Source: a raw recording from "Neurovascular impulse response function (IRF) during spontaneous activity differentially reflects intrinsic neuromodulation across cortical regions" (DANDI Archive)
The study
The authors image the dorsal cortex of awake, head-fixed mice through cranial windows and ask whether the coupling between spontaneous neuronal activity and haemodynamics depends on neuromodulation.

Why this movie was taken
It is one of many resting-state recordings, not chosen for what it shows, so it may be uneventful. No stimulus is given. The female Thy1-jRGECO1a mouse has an implanted cannula and a window over one hemisphere, anterior up (the picture may be rotated or mirrored). Left: population neuronal calcium (jRGECO1a). Middle: norepinephrine (GRAB-NE). Right: total haemoglobin, i.e. blood volume, from reflectance. All show the same field as change from each pixel's clip median; brighter is more. Single cells are not resolved. The clip runs 0-54 s, about 0.3 s per frame; every second middle and right frame is interpolated. Fluorescence was corrected for haemoglobin absorption, but vessel artefacts can remain; motion and bleaching were not corrected by the movie's makers. Spatial scale not recorded. Pupil is widest at 0-2 s; whisking and body movement are highest at 48-50 s, with a smaller rise at 16-18 s.

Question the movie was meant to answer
How do calcium, norepinephrine and blood volume vary over the cortex at rest, and how do they relate to each other and to arousal?

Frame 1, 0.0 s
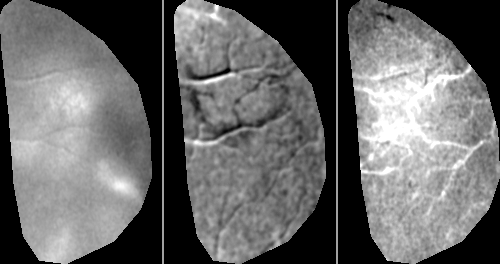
The dorsal cortex of one hemisphere is already locally active and, across its central-medial part, rich in blood. Excitatory, mostly pyramidal, neurons carry jRGECO1a, so the calcium signal pools spiking and synaptically driven activity across many cells. Locus coeruleus axons release norepinephrine widely, and GRAB-NE reports its extracellular level. Pial arteries feed penetrating arterioles and capillaries. In other work, neuronal activity dilates these vessels after about a second, while norepinephrine can constrict them through adrenergic receptors, so arousal may alter how blood volume follows firing. This recording tests that without a stimulus.

Calcium is raised in a diffuse central patch, perhaps limb sensorimotor cortex, and in a sharper, elongated posterolateral patch, while the cortex just anterior to the latter is quieter. Blood volume is highest around the central patch and toward the midline, where branching pial vessels, probably dilated arteries entering from the lateral side, stand out above their median. The posterolateral patch has no equally strong tissue response, but the oblique pial artery crossing it is already full, so earlier activity there has probably dilated its supply.

The pupil is at its widest, suggesting high arousal, yet tissue norepinephrine looks near its median. The paired bright and dark vessel edges in GRAB-NE more likely reflect brain displacement or residual absorption than local release.

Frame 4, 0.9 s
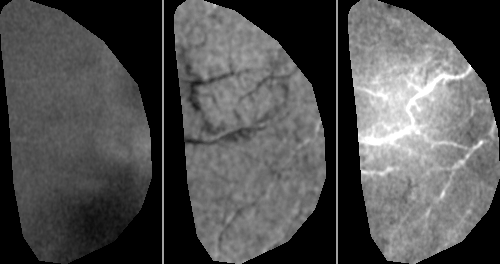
Excitatory neurons across the hemisphere quieten together within a second. The central and posterolateral calcium patches fade mostly in the first 0.3 s, about as fast as jRGECO1a can clear (half-decay about 0.4 s in mouse visual cortex, PMC4846379), so firing probably dropped abruptly. By 0.9 s posterior cortex, probably visual, falls well below its median while a lateral strip just anterior to it rises slightly. This pattern suggests a regional pause, perhaps from withdrawn thalamic or recurrent drive, rather than uniform dimming.

Blood volume lags. The central tissue stays engorged until about 0.6 s, then its diffuse signal recedes, while the winding artery that enters laterally and a trunk running on to the midline remain full. Capillary blood is probably draining before the arterial wall relaxes. The posterolateral patch shows the same order: its oblique artery stays full to 0.9 s as the surrounding tissue loses volume, so this looks like the end of an earlier response rather than a missing one.

GRAB-NE's paired vessel edges vanish, supporting brief displacement at the start, which may also have exaggerated the first calcium drop. The remaining dark vessels probably reflect uncorrected absorption; tissue norepinephrine barely changes.

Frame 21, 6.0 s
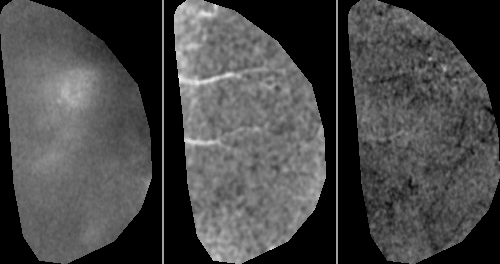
Cortical neurons sink into a deeper lull, then fire again in separate regions. Calcium reaches its trough near 2.7 s, lowest posteriorly, while a strip at the lateral edge stays relatively active. It rebounds around central and medial cortex at 3.3 s and again at 4.2 s, dips at 5.4-5.7 s, mainly posteriorly, and by 6.0 s is strongest in an anterior, more lateral patch, perhaps limb or motor cortex, suggesting shifting network activity rather than steady recovery.

Vessels lose volume more gradually, and in order. The oblique artery is back near its median by 2.4 s and the winding artery by 3.0 s, probably as their muscle regains tone, whereas the trunk running to the midline stays full to about 4 s. That trunk is therefore probably a vein, still draining blood the arteries delivered earlier. Most tissue is low by 6.0 s, possibly a delayed effect of the lull. Lateral tissue fills by 2.4 s, about 1.5 s after calcium rose there, consistent with neurovascular coupling. The new anterior patch has no blood response yet.

GRAB-NE brightens diffusely at 3.6 s but does not hold; the trunks turning from dark to bright as blood volume falls supports residual absorption.

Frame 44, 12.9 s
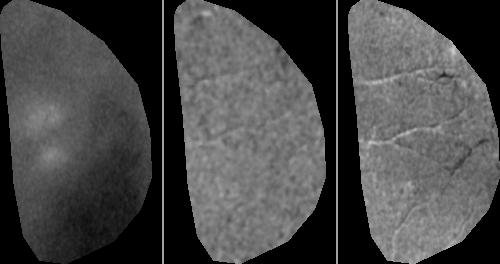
Excitatory activity keeps shifting between regions and twice spreads across most of the hemisphere. The anterior patch grows into a strong central burst at 6.9 s, with a second focus in posterior, probably visual, cortex, and is already fading at 7.2 s. By 8.4-8.7 s both have quietened and lateral, perhaps barrel or secondary somatosensory, neurons are active, then posterolateral ones at 9.6 s. At 11.4 s most of the cortex fires briefly, posterior cortex most strongly and again at 12.0 s. Two medial patches, perhaps hindlimb and parietal, peak at 12.6 s and are fading by 12.9 s, while posterolateral cortex is silent.

Blood volume follows in part: anterior and central tissue fills at 7.2 s, about 1 s after its patch first appeared, and lateral tissue stays fuller at 9.6-10.5 s while medial tissue is depleted. The refilling by 12.9 s is widespread but leads and is fullest posteriorly, where the 11.4-12.0 s firing was strongest, so coupling explains much of it. It had begun by 10.8 s, before that burst, so a shared vascular drive probably adds.

GRAB-NE is raised diffusely from 7.8 to 12.0 s, apart from a lapse at 9.6 s, most strongly at 10.2 s, while blood is low, and returns near its median as blood refills. Constriction by norepinephrine, then release from it, would fit, but so would residual absorption.

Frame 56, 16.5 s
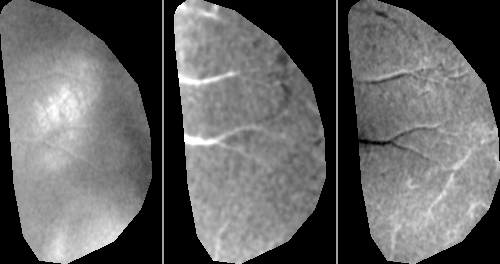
Excitatory neurons switch from a roaming, mostly lateral pattern to broad recruitment as whisking and movement rise. At 13.5-14.1 s two lateral foci, probably somatosensory, are active. By 14.7 s activity curves around posterior cortex, perhaps through higher visual areas. After a lull at 15.3 s, central-anterior neurons, perhaps limb or motor, fire strongly at 15.9 s; by 16.5 s medial and posterior cortex join them, suggesting a shared arousal or movement drive.

Blood volume drops to a trough at 14.1-14.7 s, possibly after the earlier posterior silence. The oblique posterolateral vessel and its tissue fill by 15.9 s, about 1 s after the posterior arc, as in functional dilation. The central patch has no comparable response yet.

As that vessel fills, the medial trunks lose volume, supporting artery and veins respectively. The trunks' GRAB-NE swing from dark to bright probably reflects residual absorption; tissue norepinephrine rises slightly during the blood trough, without a clear surge before the neuronal one.

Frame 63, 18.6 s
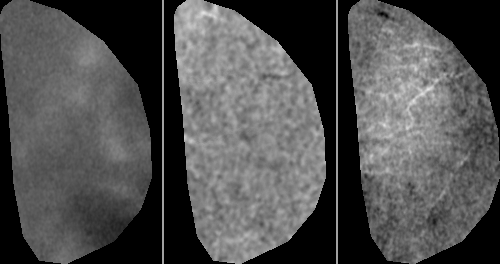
Excitatory neurons sustain the movement-linked surge for about a second, then quieten as the whisking and movement bout wanes. Posterior, probably visual, cortex drops out first, between 16.8 and 17.4 s, while central neurons and a more lateral focus, perhaps barrel cortex, stay active. A brief lateral patch fires at 18.3 s, but by 18.6 s most calcium is back toward its median, falling below it posterolaterally.

Blood volume now answers the central activity. A thin, branching vessel running inward from the lateral side, probably an artery, emerges from about 17.1 s and is distinctly full by 18.0 s. Surrounding tissue fills by 18.6 s, roughly 2-3 s after central firing began, consistent with arterial dilation feeding capillaries. Posterior tissue and its oblique artery lose volume instead, about a second after calcium fell there.

The medial trunks' paired edges shrink sharply between 17.4 and 18.0 s in both GRAB-NE and blood, so brain displacement probably exaggerated the venous emptying I inferred. The trunks remain below their median afterwards, however, so part of that emptying looks real. Tissue norepinephrine rises only slightly, after firing began, and shows no clear surge.

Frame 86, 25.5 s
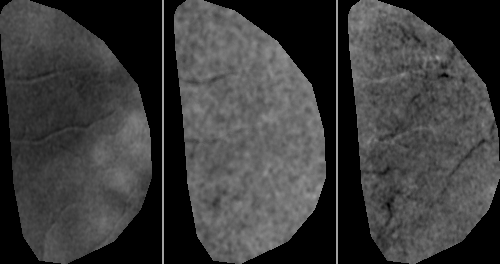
Excitatory neurons resume local firing after the post-movement lull. At 21.0 s oblique lateral bands, probably barrel or secondary somatosensory cortex, and a posterior arc are active, then a medial focus at 21.6 s. Posterior cortex falls quiet by 22.2-22.8 s, anterior-lateral neurons fire at 23.1 s, posterolateral ones at 24.6-24.9 s, and by 25.5 s several lateral and posterolateral patches are active while anteromedial cortex is low.

Blood drains centrally by 19.8 s, while an anterior artery fills and then empties by 21.0 s, suggesting dilation followed by constriction. Lateral tissue fills by 20.4 s, perhaps answering weak activity just before. The whole cortex then empties to a trough at 21.6 s and refills within 0.6 s, quiet areas included; a swing this fast and uniform favours a shared vascular drive over the local patches, perhaps exaggerated by displacement. Coupling also fails posterolaterally, where the 24.6 s burst brings no refilling by 25.5 s and the oblique artery loses volume.

Diffuse GRAB-NE jumps at the 21.6 s trough, is already falling at 22.2 s as blood returns, and drops below its median by 22.8 s. Norepinephrine-driven constriction and its release would fit, as would residual absorption. The trunks darken together in all three signals at 21.6 s, so displacement explains some swings I credited to absorption.

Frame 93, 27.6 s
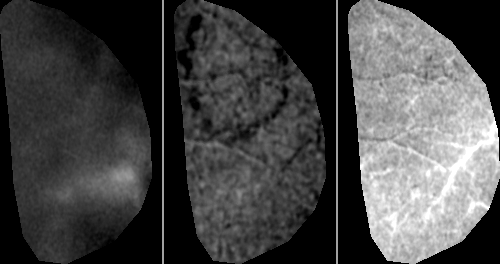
The oblique artery and its territory dilate abruptly across posterolateral cortex. After a deeper blood trough at 26.1-26.4 s, fine branches and a mid-segment fill by 27.0 s, then the trunk back to the lateral edge by 27.6 s. This suggests dilation spreading upstream, as in other work, though interpolation blurs the order. The medial trunks stay comparatively empty, supporting their venous identity.

Lateral neurons firing as a band at 26.1 s and a focus at 26.4 s probably helped trigger this, about 1 s earlier. Most cortex quietens by 27.0 s; the strong posterolateral burst at 27.3 s, already fading at 27.6 s, comes too late to start it. Quiet anterior tissue fills too, implying an added shared drive.

GRAB-NE is raised at 26.1-26.4 s, then falls as blood fills, so release from norepinephrine constriction remains possible. However, its artery darkens as it fills, indicating residual absorption, and the bright-then-dark ring ignores anatomy and is probably optical.

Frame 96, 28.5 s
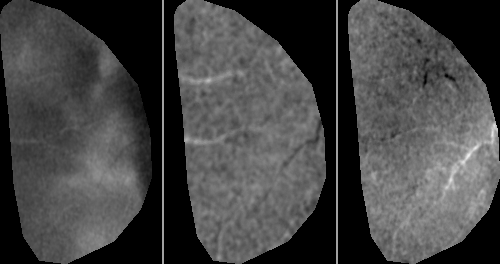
The oblique artery's territory drains almost as abruptly as it filled. Its distal branches and surrounding tissue lose volume first, by 27.9-28.2 s, while the trunk narrows but stays full to 28.5 s, probably as arterial muscle regains tone. Quiet anterior tissue falls furthest and its small vessels drop below their median, consistent with the earlier lull plus a shared vascular drive. The burst at 27.3 s may be sustaining the trunk, but it does not keep the tissue full.

Excitatory activity keeps moving: an anterolateral strip fires at 27.9 s, a strong lateral patch at 28.2 s, then weaker, broader posterior and posterolateral activity at 28.5 s. These have no clear blood response yet.

Diffuse GRAB-NE recovers as blood drains, again allowing norepinephrine-driven constriction, but the medial trunks brighten in calcium too, favouring a shared optical cause. Their paired edges in blood fade by 28.2 s, so displacement may have exaggerated the dilation I described and weakens my venous evidence.

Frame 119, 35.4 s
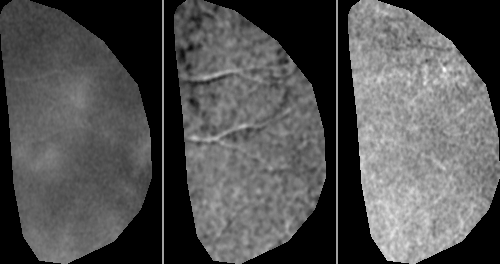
Posterolateral vessels now answer the 28.2-28.5 s activity: the oblique artery's tissue refills by 29.4 s, about 1 s later, although most neurons have already quietened. A pair of branches converging on a medial trunk emerges at 29.7 s and still stands out at 30.9 s as the artery thins. Filling that passes from artery to draining vein would explain this order and restores some of the venous evidence I had discounted.

Blood then swings across the whole cortex. Patches at 31.8 s are weak, most neurons are quiet by 32.1 s, and blood falls to a trough at 33.0 s, deepest centrally and anteriorly, as a delayed effect of that lull might. Anterolateral neurons fire at 33.0 s and posterior ones at 33.6 s; both territories fill by 34.2 s, but so does nearly all other cortex, implying an added shared drive.

The interval's main burst follows: at 34.8-35.1 s posterior, medial and central neurons fire together over most of the hemisphere. Blood, falling after its surge, turns upward by 35.4 s, most clearly medially, consistent with coupling. Calcium has by then faded to a central-anterior and a medial patch. The trunks darken with paired edges at 34.8 s, so displacement accompanies the burst.

Diffuse GRAB-NE is lowest when tissue is full, at 30.0 and 34.2 s, and rises briefly at 33.6 s, after the trough. The dark ring deepens as blood fills, favouring residual absorption or optics over norepinephrine release.

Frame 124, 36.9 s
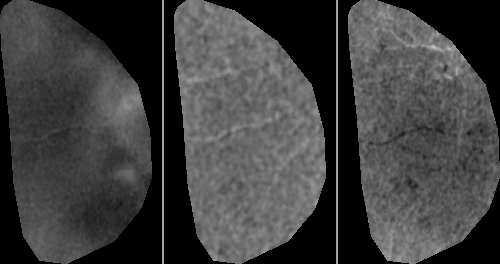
Cortical tissue loses its blood as firing dies away, although the central cortex, which fired last, drains deepest. The central-anterior patch rekindles briefly at 35.7 s, then activity falls, lowest posteriorly at 36.3 s and almost everywhere by 36.6 s. An anterolateral strip and a compact posterolateral focus fire by 36.9 s, too recently for a blood response.

Blood drains from 36.0 s. Loss of neuronal drive across most of the cortex could explain this, but the central depth suggests that a shared constriction overrides the weak local signal there. The posterolateral artery thins and fades, and the branching medial trunk then falls below its median, an order consistent with reduced inflow before venous emptying. Anterior vessels behave oppositely: a branch near the lateral edge is full at 35.7-36.0 s, and the anterior artery, initially low, fills by 36.6-36.9 s. Dilation evoked by the central-anterior firing could explain this, although that patch's own tissue becomes depleted.

GRAB-NE's paired edges fade by 36.0 s, suggesting displacement has ended; the trunks then stay bright as their blood falls, as residual absorption would produce. Diffuse GRAB-NE rises briefly at 36.0 s but drops by 36.6 s while blood is also falling, weakening the opposition I described.

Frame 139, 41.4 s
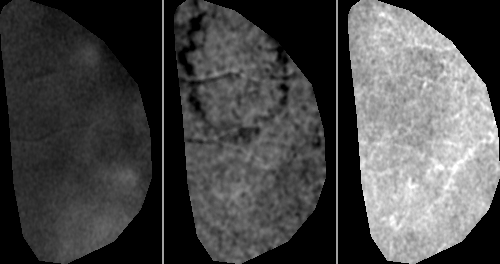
Blood volume surges across the whole cortex twice, at 38.4-39.0 s and again at 41.4 s, with a trough at 40.2 s between, so a shared vascular drive still dominates local coupling. The first refill accompanies medial and posterior neuronal firing at 37.8-38.1 s, but starts in lateral tissue over quiet neurons and extends far beyond that firing. The second comes after calcium has sunk almost everywhere from 40.2 to 41.1 s; the anterolateral, posterolateral and posterior patches at 41.4 s are probably too late to start it.

The vessels support separate arterial and venous roles. The medial trunks empty sharply at 37.8 s, after tissue drained, then fill above their median by 39.0 s. At 39.9 s the central trunk and one tributary stay full while the oblique artery falls below its median, as expected if veins are still draining the first surge. That artery then dilates back to its lateral edge by 41.4 s. The trunks' swing from empty to overfull in 1.2 s is fast for veins, so displacement or oxygenation crosstalk may exaggerate it.

Diffuse GRAB-NE falls during the fullest phases and rises at the 40.2 s trough, partly restoring its opposition to blood; norepinephrine withdrawal could contribute, but the recurring ring favours absorption or optics.

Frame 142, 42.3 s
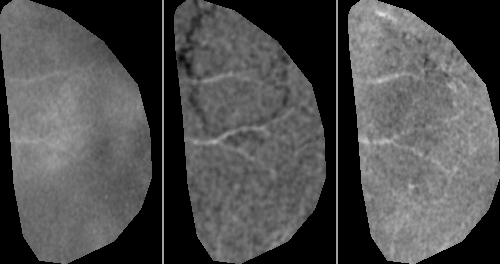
Excitatory neurons shift within a second from isolated foci to broad recruitment. The anterolateral focus fades by 41.7 s as a larger lateral patch, perhaps barrel or secondary somatosensory cortex, and a compact posterolateral edge focus fire. Activity then forms a lateral strip at 42.0 s while medial calcium climbs, and by 42.3 s it is strongest across central-medial cortex, perhaps limb and parietal areas. The lateral-to-medial order could reflect spreading recurrent activity or separate inputs.

Tissue drains from the second blood surge at the same time, most clearly centrally, so the new firing has no blood response yet. The oblique artery fades, leaving a mid-segment at 42.0 s, while the medial trunks fill, again fitting passage from artery to vein. But the trunks brighten in all three signals, so displacement, oxygenation or overcorrection may contribute; simple residual absorption would darken fluorescence as they fill.

Diffuse GRAB-NE barely changes, giving no evidence that norepinephrine release launched this recruitment; its ring weakens as blood drains, supporting an optical origin.

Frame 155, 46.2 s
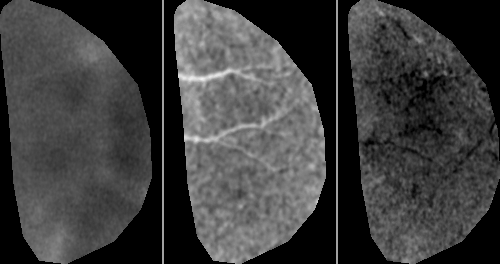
Cortical blood volume sinks into a deep trough about 2 s before the strongest movement, after a rise in GRAB-NE that does not last. Neuronal recruitment collapses first: a brief posterior burst at 42.6 s is over by 42.9 s, central-medial activity lingers to about 43.8 s, and most neurons are silent at 44.4 s. Blood drains, partly refills at 44.4 s, then falls to 46.2 s. The refill follows the central burst by about 2 s but is weakest anterocentrally, so a local response is doubtful. The final trough could be a delayed effect of the 44.4 s silence. Two posterolateral foci at 45.0 s and a sharp posterior, probably visual, burst at 45.6 s do not stop it.

Diffuse GRAB-NE rises slightly at 43.2 s, dips with the refill, peaks at 45.6 s as blood is falling, and is back near its median at the 46.2 s trough. Locus coeruleus release constricting vessels as arousal builds would therefore have to act with a delay of about half a second. The trunks and oblique artery brighten in GRAB-NE as they empty, so residual absorption contributes, while the trunks' paired edges at 44.4 s suggest displacement.

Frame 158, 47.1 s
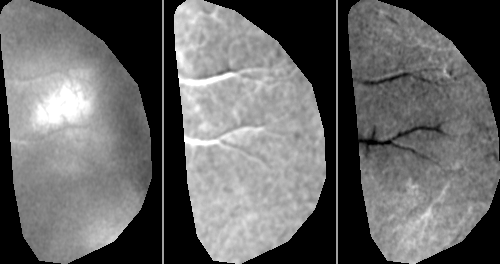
Excitatory neurons in central-medial cortex, perhaps its limb sensorimotor areas, fire together in the strongest burst of this interval, about a second before the movement peak. A posterolateral focus builds first and is already strong at 46.8 s. The central patch is only faint then but intense by 47.1 s, so recruitment is abrupt, perhaps a motor command or feedback from a movement already starting.

Its own tissue has no blood response yet. Posterior tissue instead refills from 46.5 s, and the oblique artery emerges by 47.1 s, about 1-1.5 s after the posterior burst at 45.6 s, consistent with local coupling; interpolation blurs the artery's onset. The medial trunks go on emptying as that tissue fills. In other mice, large draining veins lose haemoglobin early in locomotion, before the tissue fills (PMC11931294); something similar may be happening here, though the anterior trunk's paired edges suggest displacement.

Diffuse GRAB-NE, near its median at 46.2 s, jumps across the whole field by 46.8 s, exceeding its 45.6 s level. Because blood is recovering, residual absorption should lower this signal, strengthening the case for norepinephrine release before the movement peak and weakening the idea that it simply holds vessels constricted. A jump this brief and uniform could still be partly optical.

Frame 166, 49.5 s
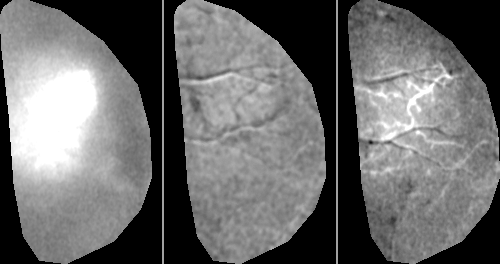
Central-medial neurons, probably limb sensorimotor cortex, are recruited far more strongly as whisking and movement peak, and this time their own blood supply responds. The 47.1 s burst fades by 47.7 s, after an oblique lateral band, perhaps barrel cortex, fires at 47.4 s. Central activity rebuilds from 48.0 s and spreads toward the midline and posteriorly by 49.5 s, while posterior cortex is depressed at 49.2 s, so this is regional drive, perhaps motor command plus limb feedback.

The winding central artery, probably the one that filled at 18 s, appears by 48.0 s, about 1 s after the first burst. Its medial branches then fill and it is widest at 49.5 s, while posterior tissue, and by the end the oblique artery, lose volume. This is the clearest local coupling so far. The medial trunks empty further to 48.6 s, as draining veins do early in locomotion (PMC11931294), though paired edges leave displacement possible.

Diffuse GRAB-NE eases by 48.0 s but stays above its median through peak movement, even over blood-rich cortex where residual absorption should lower it, so modest norepinephrine release with arousal is plausible. Its relief-like edges at 47.4 s appear after the 46.8 s jump, so displacement alone does not explain that jump, although movement may add to the signal. The artery's dark outline at 49.5 s fits residual absorption.

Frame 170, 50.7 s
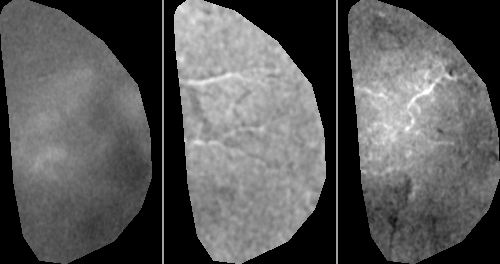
Excitatory neurons in central-medial cortex stop firing together as the movement bout ends. The burst collapses by 49.8 s to a small central focus, so its shared drive was probably withdrawn abruptly. A weaker second phase follows: an oblique central strip at 50.1 s, joined by a separate posteromedial focus at 50.4 s, perhaps forelimb and hindlimb fields receiving limb feedback. Both fade by 50.7 s.

Blood outlasts this firing. The central artery stays wide to 49.8 s, then its side branches recede and it thins, while surrounding tissue remains full, as if capillaries drain after arterial tone returns. Posterior tissue empties further, following its 49.2 s depression or losing blood to surround constriction. The trunks' dark edges largely disappear by 50.4 s, so displacement probably exaggerated the venous depletion I described.

Diffuse GRAB-NE dips at 49.8 s, then rises by 50.4-50.7 s even over blood-rich cortex, so delayed norepinephrine release could contribute to arterial narrowing. Its brightening trunks, the anterior one faintly visible in calcium, keep an optical contribution likely.

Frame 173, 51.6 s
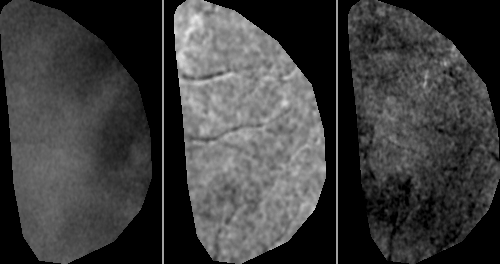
Central cortex loses its functional hyperaemia once the firing that drove it has ended. The central artery thins from its distal, winding end by 51.0 s, its trunk fades by 51.3 s, and only a short side branch remains at 51.6 s, probably as arterial muscle regains tone. A medial venous tributary briefly fills at 51.0 s, consistent with blood passing onward, before tissue empties. The drain comes about 2 s after the 49.8 s neuronal collapse, but anterior and lateral tissue fall too, suggesting added shared constriction.

Posterior and posterolateral neurons pause sharply at 51.0 s, then a compact posterolateral focus and a lateral patch, perhaps barrel cortex, burst at 51.3 s and are silent by 51.6 s. This looks like brief synchronous rebound, too recent for a blood response.

Diffuse GRAB-NE peaks near 51.0 s and eases as blood falls, so norepinephrine could contribute only with a delay. The trunks turn dark with bright edges while blood drains, opposite to simple residual absorption, favouring displacement.

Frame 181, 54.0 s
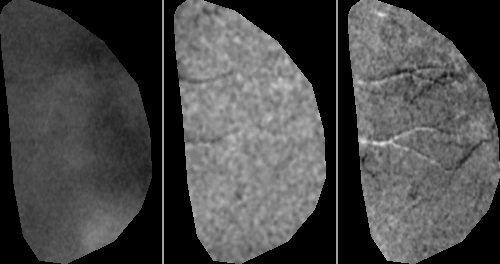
The cortex refills with blood after its post-movement drain, then arteries and veins diverge. Tissue volume rises steeply from 51.9 to 52.8 s, about 1 s after the posterolateral and lateral bursts at 51.3 s, and lateral tissue stays fullest, consistent with local coupling. Anterior and medial tissue also fills while its neurons fall quiet, so a shared vascular drive is again likely. Tissue dips once more at 53.4 s, deepest anterolaterally where calcium has been low since 51.6 s, and recovers by 54.0 s. The oblique artery and anterior vessels drop below their median from 53.4 s while the central trunk and both tributaries stay full, as expected of veins still draining the surge after inflow narrows.

Lateral neurons, perhaps somatosensory, fire from 52.5 to 53.1 s and fade by 53.7 s; a small medial focus fires at 53.4 s; a posterior focus, probably visual, fires at 51.9 s and again at 54.0 s, too late for a blood response.

Diffuse GRAB-NE falls as blood returns, so norepinephrine withdrawal may aid dilation. Paired edges suggest displacement at 52.5-52.8 s, but venous filling outlasts them; the trunks' darkness in calcium and GRAB-NE then fits residual absorption.

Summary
Excitatory neurons, arteries, capillaries and veins form a supply loop: firing can dilate arteries, tissue fills, then veins drain, while locus coeruleus norepinephrine may alter vessel tone. At 0 s, with the pupil widest, central tissue was blood-rich and two calcium patches faded within a second. Activity then moved between lateral, posterior and central-medial cortex in bursts lasting about a second, some nearly hemisphere-wide (6.9, 11.4, 34.8 s). Around the small movement bout (15.9-17.1 s), central neurons fired, and a winding artery and its tissue filled by 18.6 s. From 19 to 46 s blood also surged and drained across the whole hemisphere, often out of step with overall firing (21.6-22.2, 27.6, 38.4-41.4 s). Blood reached a deep trough at 46.2 s, just after a brief GRAB-NE rise. Central-medial neurons fired strongly at 47.1 s and again near 49.5 s with peak movement; the winding artery dilated, then narrowed by 51.6 s. Tissue refilled by 52.8 s, and by 54.0 s arteries had emptied while veins remained full.

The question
This movie answers it partly. Blood volume has two parts. A shared part carries about 70% of its smoothed variance and follows mean calcium poorly (correlation below 0.3). Once each region is compared with the hemispheric mean, blood follows calcium by about 0.9 s (correlation 0.53; time-shifted controls stay within about 0.1), also between 19 and 46 s (about 0.35-0.4). The winding artery follows nearby firing well (0.66 at 0.6-0.9 s); the oblique artery does not do so reliably. Such local and global components are known in visual cortex, where the global one tracks pupil diameter (PMC4922613). Calcium rises with movement, though this rests on two bouts. Diffuse GRAB-NE weakly opposes blood (-0.37) and is raised at 7.8-12 and 46.8-51.3 s, the second with movement; a wide pupil at 0 s brings no rise. A mutant sensor in another mouse shows similar opposition (-0.27), bright trunks and a 1% rise with arousal, so norepinephrine's control of coupling stays unresolved.

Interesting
1. Medial trunks empty while arteries or tissue fill (16-18, 47-49 s) and stay full after arteries narrow (2-4, 54.0 s). Early venous emptying during locomotion is known (PMC11931294), and the later filling suggests blood passing from artery to vein. Confidence is moderate, because trunk edges also shift with displacement. Motion-registered vessel diameters, flow direction and separate oxy- and deoxyhaemoglobin would test this.

2. Broad blood surges occur over largely quiet cortex (27.6, 41.4 s). They could reflect vasomotion, systemic pressure or subcortical modulation. I am fairly sure of the mismatch, unsure of its cause. Recording blood pressure, respiration and acetylcholine, and locally blocking adrenergic receptors, would help separate these.

3. Central-medial neurons fire abruptly at 47.1 s, before the 48-50 s movement peak, and GRAB-NE jumps by 46.8 s, before vessel edges show displacement. This might be motor preparation primed by norepinephrine. Confidence is low: movement onset is not resolved, and a sensor blind to norepinephrine can rise as much. Aligning many bouts to onset, comparing with the mutant sensor in the same cortex and silencing locus coeruleus would test it.

